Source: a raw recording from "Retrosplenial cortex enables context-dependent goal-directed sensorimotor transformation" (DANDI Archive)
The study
Thirsty head-fixed mice can lick for water within 1 s of a 3 ms single-whisker deflection, rewarded in only one of two background noises. The study asks how context changes cortical activity flow from sensation to movement.

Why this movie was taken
One of many sessions where a blue laser is aimed at one cortical site per trial to excite inhibitory neurons; not chosen for its content. Awake mouse PB187 (VGAT-ChR2, inferred), left dorsal cortex through the skull, widefield jRGECO1a dF/F (-3.1% black to +10.4% white): brighter means more population calcium, no single cells. Blood volume also alters brightness (uncorrected); a bright spot under the laser would be artefact. Anterior right, lateral up, midline along bottom; top right corner is outside the brain. 27.8 µm pixels, enlarged 2x; 0.1 s per frame (5 averaged). Four 5 s trials joined, so the picture jumps at 5, 10, 15 s. Brown noise (whisker unrewarded); no lick responses. Whisker at 1.0 and 6.0 s; no stimulus at 11.0 and 16.0 s. Laser (x%, y% from top left): 1-2 s (61,17); 6-7 s control site off left edge; 11-12 s (72,31); 16-17 s (72,74). Approximate atlas: whisker S1 (36,42), S2 (34,26), whisker motor (70,81), tongue/jaw S1 (61,41), M1 (74,52), anterolateral motor (80,66), retrosplenial (43,90).

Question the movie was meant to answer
Does cortical brightness change around whisker or laser onset, where and when, and does it differ between trials?

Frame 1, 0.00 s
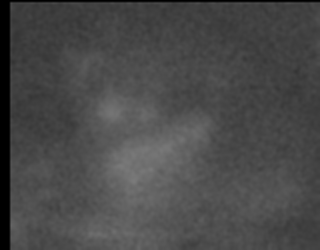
The left dorsal cortex of an awake mouse is already active one second before the first whisker deflection. jRGECO1a reports the pooled calcium of many neurons, probably including much superficial dendrite and axon signal. A whisker deflection normally travels through brainstem and thalamus to whisker S1, then to S2 and whisker motor cortex; in trained mice, frontal and tongue-jaw areas can then drive licking. Here brown noise marks the whisker as unrewarded, and no lick responses follow. The laser excites ChR2-bearing inhibitory neurons, whose GABA should silence nearby pyramidal cells, testing whether each site is needed.

At this moment activity is modest and patchy, at most roughly 3% dF/F by the grey scale. The strongest signal forms an oblique band medial to whisker S1, reaching forward toward tongue-jaw S1 and M1, probably over limb and trunk somatosensory cortex. A compact focus sits at whisker S1, with weaker signal near retrosplenial cortex and in frontal motor cortex, while most lateral cortex is quiet. With no stimulus yet, this pattern is ongoing activity, perhaps from limb movement, posture or spontaneous whisking, although behaviour is not visible and uncorrected blood volume may contribute. Evoked responses must be judged against this uneven baseline.

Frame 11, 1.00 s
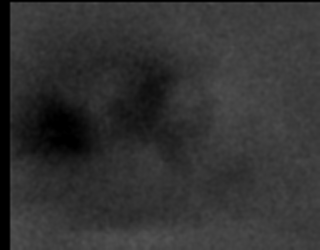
Before any response to the stimulus can be seen, ongoing activity in posterior and somatosensory cortex collapses. The whisker S1 focus strengthens briefly, to about 4% dF/F at 0.1 s, then fades along with the medial somatosensory band, whose last remnant is gone by 0.7 s. At 0.4 s a trough opens within one frame behind whisker S1, probably in visual cortex. It partly refills by 0.9 s, as whisker S1 also recovers for a moment, then at 1.0 s visual cortex drops abruptly to near the -3% floor. A second trough then forms over anterior whisker S1 and neighbouring somatosensory cortex, while a weak rise near tongue-jaw S1 comes and goes.

The first decline starts well before the whisker and laser, so neither caused it. Probably many neurons in these areas lost excitatory drive together, as in the slow fluctuations of quiet wakefulness. The posterior trough's onset within about 0.1 s and its partial refilling favour a neural origin, though rising blood volume, absorbing light, could deepen it.

At onset, whisker S1 shows no evoked rise and the laser site no clear change. Any response will begin from a depressed baseline.

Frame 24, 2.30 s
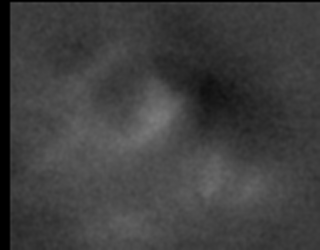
Cortex swings between deep suppression and brief reactivation, and no clear whisker response stands out. At 1.1 s probable visual, auditory and whisker cortex sink together, with about a fifth of the field near the display floor. Visual cortex then alternates almost frame by frame, dropping at 1.3 s, refilling at 1.4 s and dropping again. At 1.7 s anterior whisker S1 flashes from about -1.4% to +2.6% dF/F inside this suppressed cortex, and it is largely gone by 1.9 s. In awake mice visual and retrosplenial cortex show spontaneous bouts near 5 Hz (PMC12894671), and shared thalamocortical rhythms could do this here. A whisker response 0.7 s late is unlikely, and the flash lies well away from the laser target.

Tongue-jaw S1 is low from 1.1 s, and by 2.0-2.1 s a trough at the floor covers tongue-jaw S1 and reaches M1. It lies medial to the laser target and peaks after laser offset, so it does not look like simple local GABAergic silencing. No light spot appears at the target, although cortical targets gave spots in other sessions, so effective illumination is unconfirmed.

By 2.3 s activity returns along the anteromedial edge of whisker S1, in two frontal foci near M1 and whisker motor cortex, and weakly in retrosplenial cortex, while tongue-jaw S1 lags. Such fast recovery favours neurons over blood.

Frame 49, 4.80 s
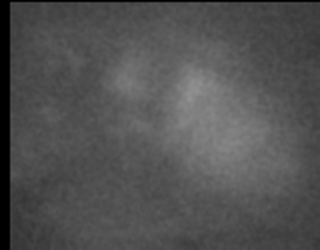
Sensorimotor cortex runs through repeated spontaneous activations, in whisker cortex first and in tongue-jaw cortex last. From 2.7 s activity gathers anteromedial to whisker S1, and by 2.8-2.9 s a ring of whisker S1 neurons reaches roughly 4% dF/F, with M1 and medial frontal cortex rising alongside. Tongue-jaw S1 joins, having recovered by 2.6 s, and all of this falls by half at 3.0 s.

At 3.5 s a new trough opens near tongue-jaw and limb S1. Anterior whisker S1 then flashes to nearly 4% at 3.6 s, drops at 3.7 s, returns weakly at 3.8 s and sinks into a trough by 4.0 s. The same place flashed at 1.7 s, so this local circuit is probably being driven rhythmically. Such reversals from frame to frame are too fast for blood volume.

By 4.4 s a faint band crosses tongue-jaw S1 toward M1. By 4.7 s tongue-jaw S1, M1 and adjoining anterolateral motor cortex are active together, peaking at roughly 5%, while posterior retrosplenial cortex dips briefly at 4.6 s. Direct post-inhibitory rebound is unlikely this late. Recurrent corticocortical and thalamic loops probably recruit these linked areas, perhaps with facial movement, although no lick response was recorded. The next trial therefore cannot be assumed to start from a quiet motor cortex.

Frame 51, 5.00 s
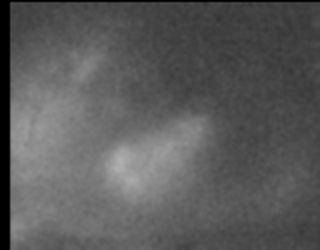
Two separate trials meet here, so the apparent shift from frontal to posterior cortex is not a wave of activity. In the last 0.1 s of the first trial, the M1 and anterolateral motor rise is already subsiding. Neurons near tongue-jaw S1 stay active in a tighter focus, alongside the patch anterior to whisker S1 and S2. The linked areas therefore decay at different rates, suggesting that each also has local drive.

The second trial opens one second before its whisker and laser with posterior and medial cortex active. An oblique band medial to whisker S1, probably trunk and limb somatosensory cortex, reaches roughly 5-6% dF/F. Broad activity covers probable visual cortex, with a lateral streak behind S2. Tongue-jaw S1 and lateral frontal cortex sit near baseline. The band resembles the first trial's start, so it may be a recurring ongoing state, perhaps from posture or limb movement. The posterior rise is much stronger; arousal, visual input or blood volume could contribute. Without stimulus or laser yet, neither explains it.

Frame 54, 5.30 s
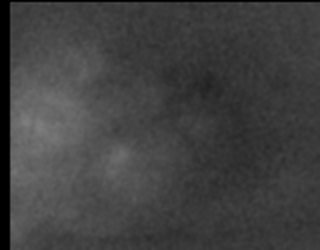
Somatosensory cortex is losing its ongoing activity before the second trial's whisker and laser, much as it did early in the first. In the oblique trunk and limb band, the signal falls from roughly 5-6% to 1-2% dF/F within 0.3 s. The arm reaching toward tongue-jaw S1 nearly disappears, while a small focus medial to whisker S1 survives. In Thy1 mice single-neuron jRGECO1a signals fall by half in roughly 110-180 ms (PMC6181368), so a loss this fast means spiking in the band probably dropped abruptly as shared excitatory drive was withdrawn, perhaps when a movement ended.

Probable visual cortex holds its activity at 5.1 s and then fades more slowly, so the two regions are not simply following one drive. Meanwhile neurons beside tongue-jaw S1 and toward M1 sink slightly below baseline, with a shallow compact trough, under 1%, by 5.3 s. No laser is on, so this area can dip without optogenetic inhibition, though the dip is far shallower than the first trial's trough and says little about its cause. The whole field also dims, so arousal or blood volume may contribute.

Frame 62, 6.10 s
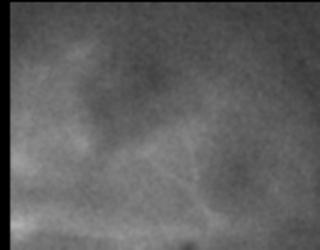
Whisker S1 is spontaneously active before the second deflection: a focus along its anterior edge at 5.4-5.6 s shifts into the area by 5.8 s. Local recurrent or thalamic drive, perhaps from spontaneous whisking, could sustain it while the trunk and limb band fades. By 6.0 s neurons anterolateral to whisker S1 and between M1 and whisker motor cortex are in troughs.

Then, at 6.1 s, limb, trunk and other medial cortex rises together by about 3% dF/F, with a smaller rise frontally. Whisker S1 gains only about 1%, less than the field around it, so this is not a clear local whisker response spreading outward. Similar fast medial rises follow the whisker in nearly all whisker trials of three other calcium recordings from this dataset, with or without licking. None follows the laser alone in their four no-stimulus trials. Whisker-evoked arousal or a startle-like movement is therefore the better explanation, and scattered laser light is unlikely.

Retrosplenial cortex, the midline and thin vessel-like lines brighten too. In a calcium-insensitive mouse the midline, its vessels and posteromedial cortex also brighten by several percent around licking, so brain motion or blood probably contributes most there. The limb rise is harder to explain that way.

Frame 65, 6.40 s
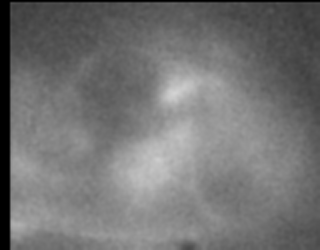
Limb and trunk somatosensory cortex activates first, then probable mouth or nose cortex and frontal motor cortex rise together, while whisker S1 stays largely in its trough. By 6.2 s neurons in the oblique band medial to whisker S1 rise sharply. At 6.3 s a second focus emerges between whisker S1 and tongue-jaw S1, and at 6.4 s it sharpens to roughly 7% dF/F. M1 and tongue-jaw S1 climb alongside it rather than after it, and anterolateral motor cortex follows closely.

This pattern does not fit a simple whisker S1-to-motor cascade. It would suit a brief body and facial movement, perhaps triggered by the whisker, with limb and facial sensory feedback exciting each area through thalamus. Spontaneous recruitment remains possible. The first trial showed no such early sequence, but its baseline and laser site differed.

A dim patch remains near whisker motor cortex between active limb and frontal areas. The laser is off cortex here, so local silencing cannot produce it.

The midline rise and vessel-like lines of 6.1 s weaken at 6.2 s with the laser still on, then partly return, so steady scattered light is unlikely and brain motion more plausible.

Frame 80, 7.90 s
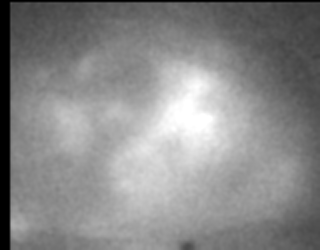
Sensorimotor cortex goes through two surges, the second and larger one well after whisker and laser have ended. Limb and trunk cortex peaks at 6.6 s at roughly 9% dF/F, along with the midline and vessel-like lines, then falls by 6.9 s while the probable mouth or nose focus persists. Medial and limb areas brighten again briefly at 7.1 s, and by 7.4 s the limb band is nearly alone, so body-part areas are switching on and off separately.

By 7.6 s the band rebuilds, strongest at its anterior tip, probably forelimb cortex. By 7.9 s activity engulfs tongue-jaw S1 and nearby M1, exceeding the 10.4% display limit, while anterolateral motor and probable visual cortex rise moderately. Whisker S1 also gains about 3-4%, but stays below its neighbours. Perhaps a forelimb-and-face movement such as grooming drives this through sensory feedback and motor loops; no lick response was recorded.

The midline signal is weak before laser offset and returns at 7.1 s with no laser, so it does not need laser light. With the laser at the control site, such late surges do not require rebound from local inhibition.

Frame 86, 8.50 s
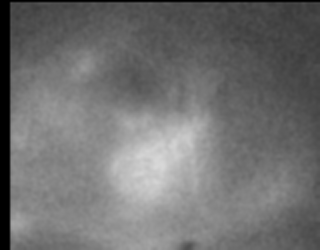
The second surge peaks at 8.1 s across face and limb cortex together, and face activity then ends sooner. Tongue-jaw S1, forelimb and hindlimb cortex all peak at 8.1-8.2 s, with tongue-jaw, forelimb and adjoining M1 at or near the display limit, so saturation hides the true peak there. By 8.5 s tongue-jaw S1 has fallen to about 4% dF/F, whereas hindlimb and trunk cortex remains at roughly 7-8%, with a weaker forelimb arm. Limb cortex was already active before the face joined, so this is better read as a long limb and body drive with a briefer facial part added, probably through sensory feedback and motor loops.

The fall in tongue-jaw S1 by 8.3 s is close to the indicator's own decay, so spiking there probably dropped sharply while input to limb cortex continued. Probable visual cortex also fades, and medial frontal activity outlasts lateral frontal activity. Anterior whisker S1 becomes a relative trough, so whisker input is an unlikely driver.

The midline and vessel-like lines strengthen at 8.0-8.2 s with no laser on. Brain motion or blood during movement fits, and may inflate the peak.

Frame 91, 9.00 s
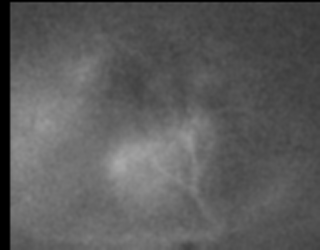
Limb and trunk cortex winds down after the second surge, with no new recruitment there. Its signal falls from roughly 7-8% to 4% dF/F over 0.5 s, slower than jRGECO1a's half-decay in Thy1 neurons, roughly 110-180 ms (PMC6181368), so firing probably tapers off rather than stopping at once. The forelimb arm and medial frontal activity dwindle first. A small focus at the posterior edge, probably trunk cortex, stands out at 8.8-8.9 s and fades last, perhaps because trunk feedback from a posture change outlasts limb feedback.

Posterior cortex follows a different course: the streak behind S2 peaks around 8.8 s and fades, while probable visual cortex dims and then rises by 9.0 s. Anterior whisker S1 stays in its trough.

The branching vessel-like lines sharpen as neural activity falls. Their gradual growth about 0.7 s after the surge peak makes a delayed blood-flow or oxygenation response more plausible than earlier notes allowed, though a sustained brain shift remains possible.

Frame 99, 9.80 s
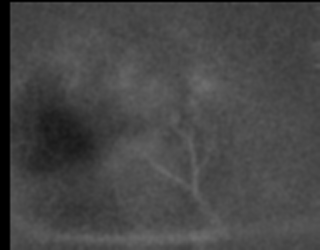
Posterior cortex falls from moderate activity into a trough, with no whisker or laser event to cause it. From 9.0 to 9.4 s, limb, trunk and probable visual cortex continue to fade. At 9.5 s a compact trough opens near posterior retrosplenial cortex, then refills by 9.6 s as a larger one appears in probable visual cortex. By 9.8 s it deepens to roughly -1.5% dF/F and extends toward the back of whisker S1.

Indicator decay alone would return the signal toward baseline, so ongoing firing probably dropped below its usual level. The rapid opening and refilling favour a brief loss of synaptic drive, moving between areas or striking them separately, over blood volume. The first trial's posterior trough was similar but deeper, suggesting a recurring down-phase.

Anterior whisker S1 recovers from its trough, and a weak focus appears near tongue-jaw S1. The vessel-like lines outlast neural activity by over a second, consistent with slow vascular change or sustained brain shift.

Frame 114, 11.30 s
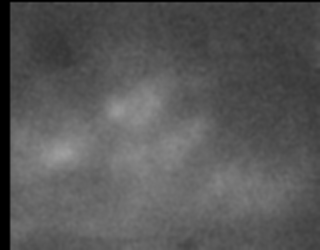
Whisker S1 flashes on and off spontaneously in a trial with no whisker deflection. In the last 0.1 s of the second trial the visual trough deepens and retrosplenial cortex sinks again. The third trial opens at 10.0 s with modest activity in an arc from whisker S1 toward tongue-jaw S1. Whisker S1 then fires up at 10.5 s, to nearly 4% dF/F, goes quiet at 10.6 s, returns more strongly at 10.7 s, fades at 10.8 s and returns again by 10.9-11.0 s. This alternation, too fast for blood, suggests a thalamocortical or recurrent rhythm, perhaps with spontaneous whisking. Frontal cortex near whisker motor cortex joins from 10.7 s.

At 11.0 s, within the first 0.1 s after laser onset, limb, medial and frontal motor cortex also rise broadly. Whisker S1 peaks at roughly 5% at 11.2 s and splits into two foci by 11.3 s, the limb band persists, and probable visual cortex climbs to a focus near 5%. The mouse may have seen the laser, but arousal or movement could also recruit this area. Probable auditory cortex dips at the same time.

The wide rise resembles 6.1 s, so whisker input is not required for such an event. Lateral frontal cortex at the laser target shows no light spot and was already quiet, so local silencing cannot be shown.

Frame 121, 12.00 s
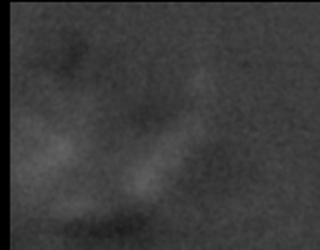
Whisker S1 switches off with no whisker stimulus and the laser aimed elsewhere. Its two foci fade from 11.3 s, and by 11.9 s its anteromedial part is below baseline, so firing probably dropped below its usual level as spontaneous drive was withdrawn. Similar troughs appeared with other laser sites, so loss of frontal input is not needed to explain it. Limb cortex outlasts it, but its band narrows and the remaining activity shifts from the forelimb end to probable hindlimb or trunk cortex. Probable visual cortex fades unevenly to about 2%, and a faint M1 trough forms by 12.0 s. Neurons around the laser target stay near baseline, so silencing remains untestable.

The midline and posteromedial cortex jump up by 11.6 s, then fall between 11.8 and 11.9 s while the laser is still on. The same strip brightens around licking in a calcium-insensitive mouse from this dataset, so brain motion or blood probably contributes. The compact retrosplenial trough left at 12.0 s is a different matter: a similar one opened at 9.5 s while the midline stayed bright, so it is more likely a local loss of firing.

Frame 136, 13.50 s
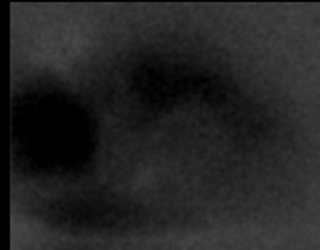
Posterior and somatosensory cortex fall together into a deep trough, 1.0-1.5 s after the laser ended. Visual and limb activity first fades, while neurons posterolateral to whisker S1, perhaps in auditory or lateral visual cortex, brighten briefly at 12.5 s. A weak rise near tongue-jaw S1 and toward M1 follows.

By 13.0 s activity drops in probable visual cortex, posterior retrosplenial cortex and anterior whisker S1, and at 13.2 s tongue-jaw S1 and M1 drop within one frame. By 13.5 s visual cortex reaches the -3.1% display floor, and an arc of low signal joins whisker S1, tongue-jaw S1 and lateral M1, while medial limb cortex is relatively spared. The near-floor area is about half of that at 1.1 s.

The first trial showed a similar posterior-plus-whisker trough forming before any laser could act, so this is probably a recurring loss of shared excitatory drive, not delayed silencing. Blood volume rising after the 11.3 s visual activity could deepen it, but limb cortex was active too and is spared, so blood alone fits poorly. The whole field also dims, perhaps with falling arousal.

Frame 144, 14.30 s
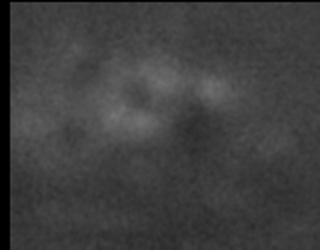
Cortex comes out of the shared trough piecemeal, and whisker S1 and tongue-jaw/M1 cortex then alternate. At 13.6 s neurons in probable mouth or nose cortex are the first to stand out, while tongue-jaw S1 beside them stays deeply low. Probable visual cortex recovers quickly from its edges inward, leaving a compact trough by 13.8 s and only a faint remnant after 14.0 s. That speed favours returning synaptic drive over blood volume draining away.

The posterior edge of whisker S1 brightens by 13.8-13.9 s, then a band from tongue-jaw S1 into M1 at 14.0 s, with anterior whisker S1 low. By 14.2 s this has reversed: whisker S1 is active, at roughly 2% dF/F, beside a tongue-jaw and M1 trough. By 14.3 s whisker S1 forms a broken ring and lateral tongue-jaw S1 is active again.

With no whisker stimulus and the laser over 2 s past, this is probably spontaneous. Local thalamocortical loops may reactivate separately, perhaps with small facial movements; competition between areas is only a guess.

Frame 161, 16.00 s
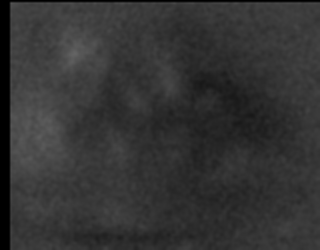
Tongue-jaw S1, whisker S1 and visual cortex keep switching within tenths of a second, across two trials and before the final laser can act. At 14.4 s whisker S1 and probable mouth cortex are active together, near 4% dF/F, and by 14.5 s mouth cortex is quiet. Tongue-jaw S1 sinks at 14.8 s, then lateral tongue-jaw S1 is active at 14.9 s while anterior whisker S1 stays low. Medial cortex dims broadly with dark midline and vessel-like lines, so blood volume or brain motion probably adds to any neural decline there.

The fourth trial begins at 15.0 s. At 15.2 s probable visual cortex is near the display floor, refills at 15.3 s, drops again at 15.4 s, and by 15.9 s is active at about 2%. At 15.4 s whisker S1 is active beside a trough from tongue-jaw S1 into M1; by 15.6 s lateral tongue-jaw S1 and M1 are active and whisker S1 has faded. Local thalamocortical rhythms, perhaps with facial movements, could do this. Both are low at 16.0 s, so strict mutual inhibition is unlikely.

A focus posterolateral to whisker S1 also appears, perhaps auditory cortex. Whisker motor cortex, the laser target, is about 1% below baseline with no light spot, leaving little activity to silence.

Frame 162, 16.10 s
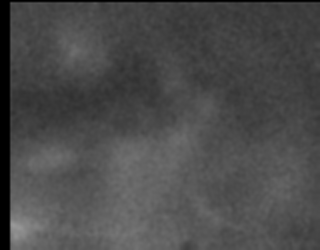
Within 0.2 s of laser onset, with no whisker stimulus, medial cortex rises together by roughly 3%, from retrosplenial through trunk and limb cortex, with a thin arm reaching tongue-jaw S1. The posteromedial corner is strongest, at about 4-5%, and the frontal trough refills. Whisker S1 stays low, and probable auditory cortex hardly changes.

Similar rises came near laser onset at 6.1 and 11.0 s, so the flash, through vision or arousal, is a candidate trigger here. In other work, 473 nm light delivered in cortex can activate visual cortex without any opsin (PMC11543908). However, four no-stimulus laser trials in other recordings of this dataset, one from this mouse, show no such rise, and this movie's first trial had none. A spontaneous movement that happened to align is at least as likely.

Lateral visual cortex behind whisker S1 drops as medial cortex rises, so scattered light alone is unlikely. The dark midline strip vanishes at once, as expected if brain motion or blood adds to the medial signal.

Neurons at the whisker motor target rise by nearly 2%, somewhat less than limb cortex, so they are not visibly silenced.

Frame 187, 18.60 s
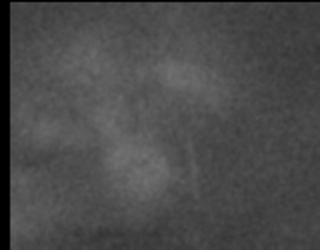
Limb and trunk cortex surges by 16.2 s, and probable mouth or nose cortex follows at 16.3-16.4 s, the same order as in the second trial. By 16.5-16.9 s both reach roughly 5-6% dF/F, with an arc of frontal motor activity, while whisker S1 lags and reaches only about 2% after 17.0 s. There is no whisker stimulus, so whisker input is not needed. A body and facial movement, spontaneous or startled by the laser flash, fits better.

Neurons around the whisker motor target remain a dim gap between active limb and frontal cortex at 16.5 and 16.9 s. A gap of similar depth lay there during the second trial's surge, when the laser was off cortex, and this one persists after 17.0 s. It therefore more likely marks an area this movement does not recruit strongly than local GABAergic silencing.

Limb cortex stays active beyond the laser, peaking again near 17.8 s and outlasting mouth and frontal cortex, then fades to about 2% by 18.6 s as a weak focus returns near mouth cortex. Probable auditory cortex brightens separately at 17.8 s. The midline signal disappears and returns after laser offset, favouring brain motion or blood over scattered light.

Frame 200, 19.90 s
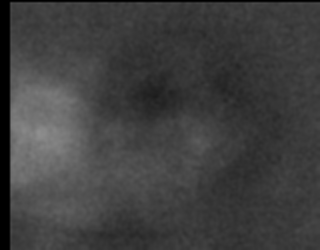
Visual cortex and somatosensory cortex go separate ways about 2-3 s after the last laser. Probable visual cortex builds from a weak patch at 18.6 s to a sustained rise of roughly 4% dF/F. With no laser flash then, the similar rise at 11.3 s need not have been visual; arousal, self-motion or ongoing thalamic drive could do this.

Meanwhile activity leaves limb cortex as neurons in probable mouth or nose cortex and lateral tongue-jaw S1 join in an arc by 19.0 s. A trough opens in probable forelimb cortex by 19.2 s. The mouth focus fades by 19.5 s. At 19.6 s a band from tongue-jaw S1 to medial cortex sinks for one frame, and at 19.7 s the mouth focus returns before giving way by 19.9 s to a trough along its medial edge. These drops seem too fast for passive indicator decay to baseline alone, so firing probably fell below its usual level, with brain motion or blood perhaps contributing.

Visual cortex stays active throughout, so this down-phase is regional. Across all four trials, ongoing activity outweighs any clear whisker or local laser effect.

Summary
In this awake mouse, each part of dorsal cortex seems to combine shared drive, probably from thalamus, arousal and corticocortical loops, with local drive of its own. Areas therefore rise and fall together at some moments and separately at others. Ongoing activity changes by several percent dF/F within a few tenths of a second, and sometimes from one frame to the next.

In the first trial, somatosensory and posterior activity collapsed from before the stimulus into a very wide trough at 1.1 s. Visual cortex then alternated, whisker S1 flashed at 1.7 and 3.6 s and formed an active ring at 2.8 s, and tongue-jaw and frontal cortex rose at 4.7 s. The second trial held two surges: limb, then mouth and frontal cortex together (6.2-6.6 s), and a larger one across face and limb cortex that peaked at 8.1 s and lasted longest in limb and trunk. In the third, without a whisker stimulus, whisker S1 flashed repeatedly (10.5-11.3 s), then visual and whisker cortex fell into a deep trough (13.5 s). In the fourth, limb then mouth cortex surged (16.2-16.9 s), and later visual cortex stayed active while somatosensory cortex sank (19.9 s). Movement probably drives some surges, but behaviour is not visible.

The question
This movie answers partly. Brightness does change near some onsets: limb and medial cortex rises by about 3% at 6.1 s (whisker plus control laser) and at 16.1 s (laser only), and by about 2% at 11.0 s (laser only), where whisker S1 was already active. At 1.0-1.1 s it falls instead. Whisker S1 shows no clear focal response at 1.1-1.2 or 6.1 s. In three other calcium recordings of this dataset, similar limb rises follow the whisker but not the laser in no-stimulus trials, so the rise at 6.1 s may be whisker-triggered, while those at 11.0 and 16.1 s are probably spontaneous or movement-related. Part of the midline and retrosplenial rise is probably brain motion or blood: both brighten in a calcium-insensitive mouse here, and related work found midline and frontal intrinsic signals in tdTomato mice (PMC8285666).

Local silencing is not shown. The tongue-jaw trough at 2.0-2.1 s is late and off target, the 11 s target was already quiet, and the dim whisker motor gap at 16.5-16.9 s also appears in the second trial with the laser off cortex. No light spot marks any target, unlike other sessions, so effective illumination is unconfirmed. Trials differ strongly, but one trial per condition and unequal baselines prevent attributing this to laser site or whisker.

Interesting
1. Visual cortex and whisker S1 switch almost frame by frame (visual at 1.1-1.8 and 15.2-15.4 s; whisker S1 at 3.6-4.0 and 10.5-11.2 s). Awake mouse visual and retrosplenial cortex show bouts near 5 Hz (PMC12894671), and these may be related, though 10 frames per second cannot fix the frequency. I am fairly confident this is neural, because such swings are far smaller in the calcium-insensitive mouse. Test with the original 50 frames per second, electrodes and pupil tracking.

2. Medial cortex rises near laser onset in three trials, two without a whisker stimulus. Chance alignment with movement, or a startle to the flash, could explain it. My confidence in a flash effect is low, because laser-only trials elsewhere lack it. Test with many laser-only trials, a masking light, ChR2-negative mice and motion correction.

3. Body-part areas combine differently between surges: limb leads mouth twice (6.2-6.4 and 16.2-16.4 s), while at 8.1 s face and limb peak together and the face ends first. These may mirror movement sequences such as grooming. I am fairly confident of the timing, but not of its cause. Test with face and paw video, muscle recordings and somatotopic mapping in the same mouse.

